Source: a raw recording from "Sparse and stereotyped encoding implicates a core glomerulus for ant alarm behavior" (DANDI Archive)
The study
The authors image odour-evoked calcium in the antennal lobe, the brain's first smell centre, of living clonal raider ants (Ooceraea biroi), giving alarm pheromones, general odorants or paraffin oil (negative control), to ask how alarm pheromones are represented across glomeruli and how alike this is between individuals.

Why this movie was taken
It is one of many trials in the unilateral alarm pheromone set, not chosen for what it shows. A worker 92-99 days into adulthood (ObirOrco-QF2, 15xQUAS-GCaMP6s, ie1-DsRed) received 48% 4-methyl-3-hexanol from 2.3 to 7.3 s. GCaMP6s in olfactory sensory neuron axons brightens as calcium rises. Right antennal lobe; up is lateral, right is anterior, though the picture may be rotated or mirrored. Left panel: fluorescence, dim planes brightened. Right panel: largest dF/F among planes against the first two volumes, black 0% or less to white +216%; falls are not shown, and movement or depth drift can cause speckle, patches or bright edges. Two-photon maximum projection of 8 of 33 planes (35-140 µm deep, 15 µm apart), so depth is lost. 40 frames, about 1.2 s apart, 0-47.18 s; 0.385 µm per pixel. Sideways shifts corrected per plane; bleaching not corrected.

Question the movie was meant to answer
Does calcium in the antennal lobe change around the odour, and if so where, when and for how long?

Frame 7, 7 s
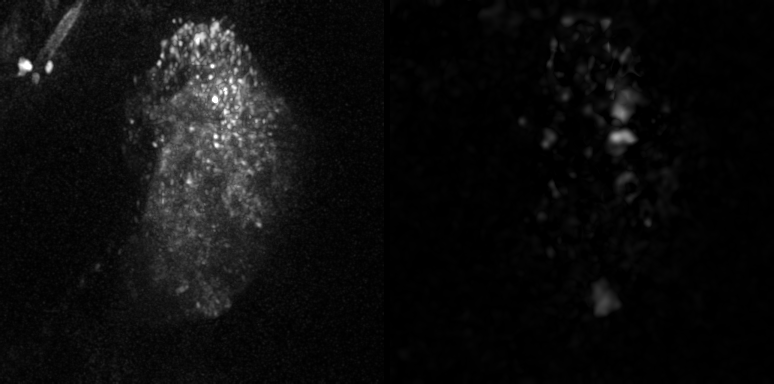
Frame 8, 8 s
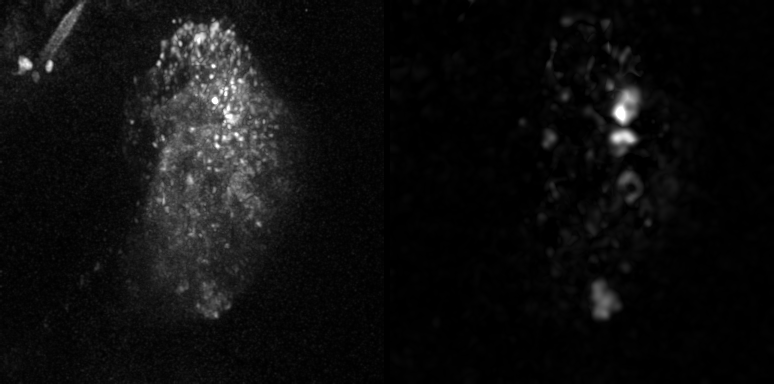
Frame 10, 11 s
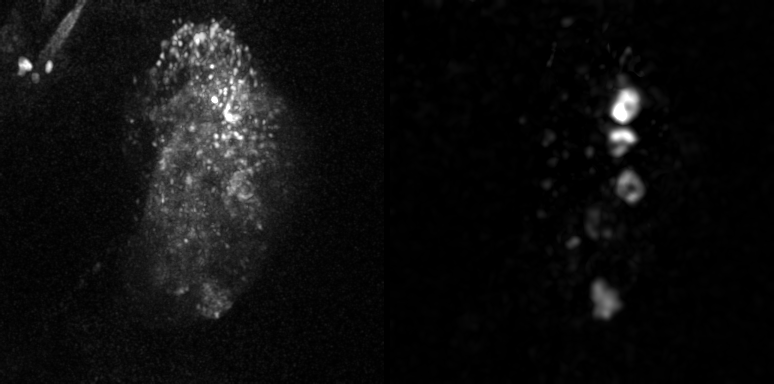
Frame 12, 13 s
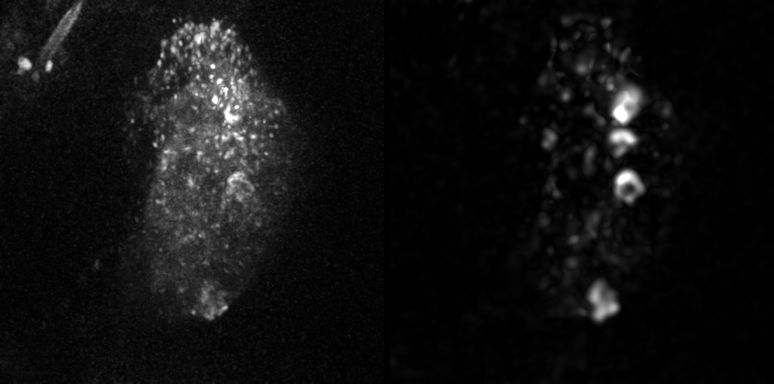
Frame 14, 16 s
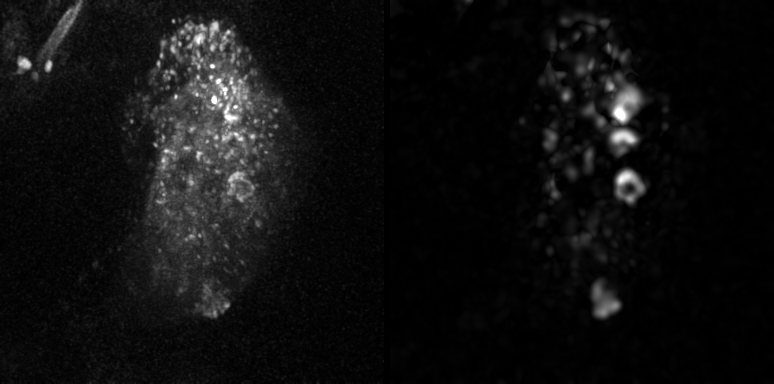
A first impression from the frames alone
The ring's axons run on a slower calcium clock than their neighbours. Frames: the first patch and neighbour plateau near 10-11 s, but the ring still climbs at 12-13 s. At 18 s, with speckle low, the ring is about as bright as at 11 s although the first patch has lost about a quarter. The notes report that the ring also outlasted the neighbour and far end in a second trial. Inference: receptors or terminals may differ in off-rate, firing persistence or calcium handling, so the input pattern for an alarm pheromone would change over time. All inputs share the same airstream, so lingering odour alone would require different sensitivities.

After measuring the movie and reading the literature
One ant smell-glomerulus responds late and lingers
In one ant given the same alarm odour twice, one ring-shaped smell-centre glomerulus filled with calcium more slowly and stayed bright longer than the other responding spots compared, in both trials; tissue drift enlarges the effect, and it was not found in two other ants.

First the limits. The decisive test, signed single-plane traces corrected for depth drift across ants, cannot be run on these projected files, and no odour profile exists. The one test of generality possible here came out against it: in two other ants given this odour, 0 of 10 drift-screened responding patches both rose late and held, though the homologous glomerulus was not identified and most pixels were screened out.

What is seen is in one ant. In 2 of 2 trials of the same alarm alcohol the ring-shaped glomerulus is out of step. In the main movie the patch, neighbour and far end reach 81-100% of their maxima by 9.7 s, when the ring is at 47%; at 18 s over 11 s the patch is at 0.68 and the ring at 1.21. The repeat gives 0.57 and 1.17. The reader's description is right.

Could projection or averaging have made it? In part. The panel takes the largest change among 8 planes, and the ring's upper arc follows lobe-wide speckle (r = 0.90 and 0.93); its 13 s brightening falls on a speckle jump. Drift-screened pixels still give 1.02 and 1.07, against 0.30-0.78 elsewhere. All 16 ring sectors hold longer than every reference, and the slowing survives when background fluorescence components are regressed out. Against this reading: in the main movie the lower-right sector exceeds the references only narrowly and half-decays with the patch, and in the repeat 8 of 44 background peaks also make returning transients. Clipping flattens the patch's top but does not change the order.

The hold is the stronger half. The lower arc's half-rise lags the patch by only 0.9 and 0.5 s, near what sequential plane scanning allows, and in the repeat the mid and far spots rise nearly as late. A low-pass of the patch fits the lower arc with 2-3.5 s; in the repeat the mid spot also needs 2-2.5 s, so the ring there is an extreme on a spread.

Mechanism is untested. Late on and late off argues, by inference, against sensitivity alone, and leaves receptor kinetics, persistent firing, terminal calcium handling and local circuits. 'A slower calcium clock' goes beyond the evidence.

The nearest work opened is in flies, where response speed depends on the neuron-odorant pair even for physically fast stimuli (PMC5696509). In this species a slower PGb decline to 3-hexanone with age is reported (PMC11265976). The source paper could not be read and may plot these traces. What is left as new is one example for one pheromone in one ant: a new case of a known kind.

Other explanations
1. Axial drift alone, about 0.15. For: upper arc tracks speckle (r = 0.90, 0.93); the max-over-planes panel can make edges bright; in the repeat 8 of 44 background peaks outside the responders also make a transient that returns (drift or weak responses), though 0 of 40 in the main movie. Against: lower arc r = -0.05 and -0.17, drift-screened pixels, and survival of the slowing with background components regressed out. Decisive signed single-plane, axially corrected traces cannot be made from these files.
2. Display clipping of the patch, below 0.05: present, but the order survives, and clipping would make the patch seem to hold longer.
3. Lingering odour with unequal sensitivity, about 0.1 as whole cause. No odour profile was recorded. Against, by inference: the ring is late on and late off, whereas sensitivity alone pairs early on with late off.
4. Plane-scan timing, at most about 0.8 s: may account for the lower arc's half-rise lag (0.9 s main, 0.5 s repeat against the patch), not the hold.
5. Dye saturation: unlikely in the main movie, where the ring is not the strongest responder.
6. Slow presynaptic inhibition or local network drive: untested.

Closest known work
Nearest: PMC5696509 (opened in passages). Drosophila sensory neurons give fast or slow excitatory responses depending on the neuron-odorant pair, and a photoionisation detector showed a physically fast odour can give slow responses. Same kind of result; fly, recorded at the antenna. 
PMC11265976 (opened in passages): same species, sensor and axons; 3-hexanone responses in PGb decline more slowly in old than young ants. Compares ages in one glomerulus for a general odorant, not glomeruli within a trial. 
PMC5960692 (opened in passages): fly sensory axons in glomeruli show on, off and prolonged odour-specific calcium responses. 
Not opened: PMC3499765 (title, a check: fly dynamics depend on receptor type) and PMC2841603 (Camponotus antennal lobe imaging). 
Left as new: one example, in one ant, for the alarm pheromone 4-methyl-3-hexanol.

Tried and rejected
Pure drift as the whole cause. Pure clipping. Taking the 13 s climb and whole-ring hold at face value (the upper arc follows speckle). Matching the ring to the slow spot seen with 6-methyl-5-hepten-2-one in the same ant: pattern correlation after registration only 0.52, the shift puts it nearer the neighbour, and its trace follows speckle at about 0.8. Finding a ring-like responder in two other ants: 0 of 10 patches.

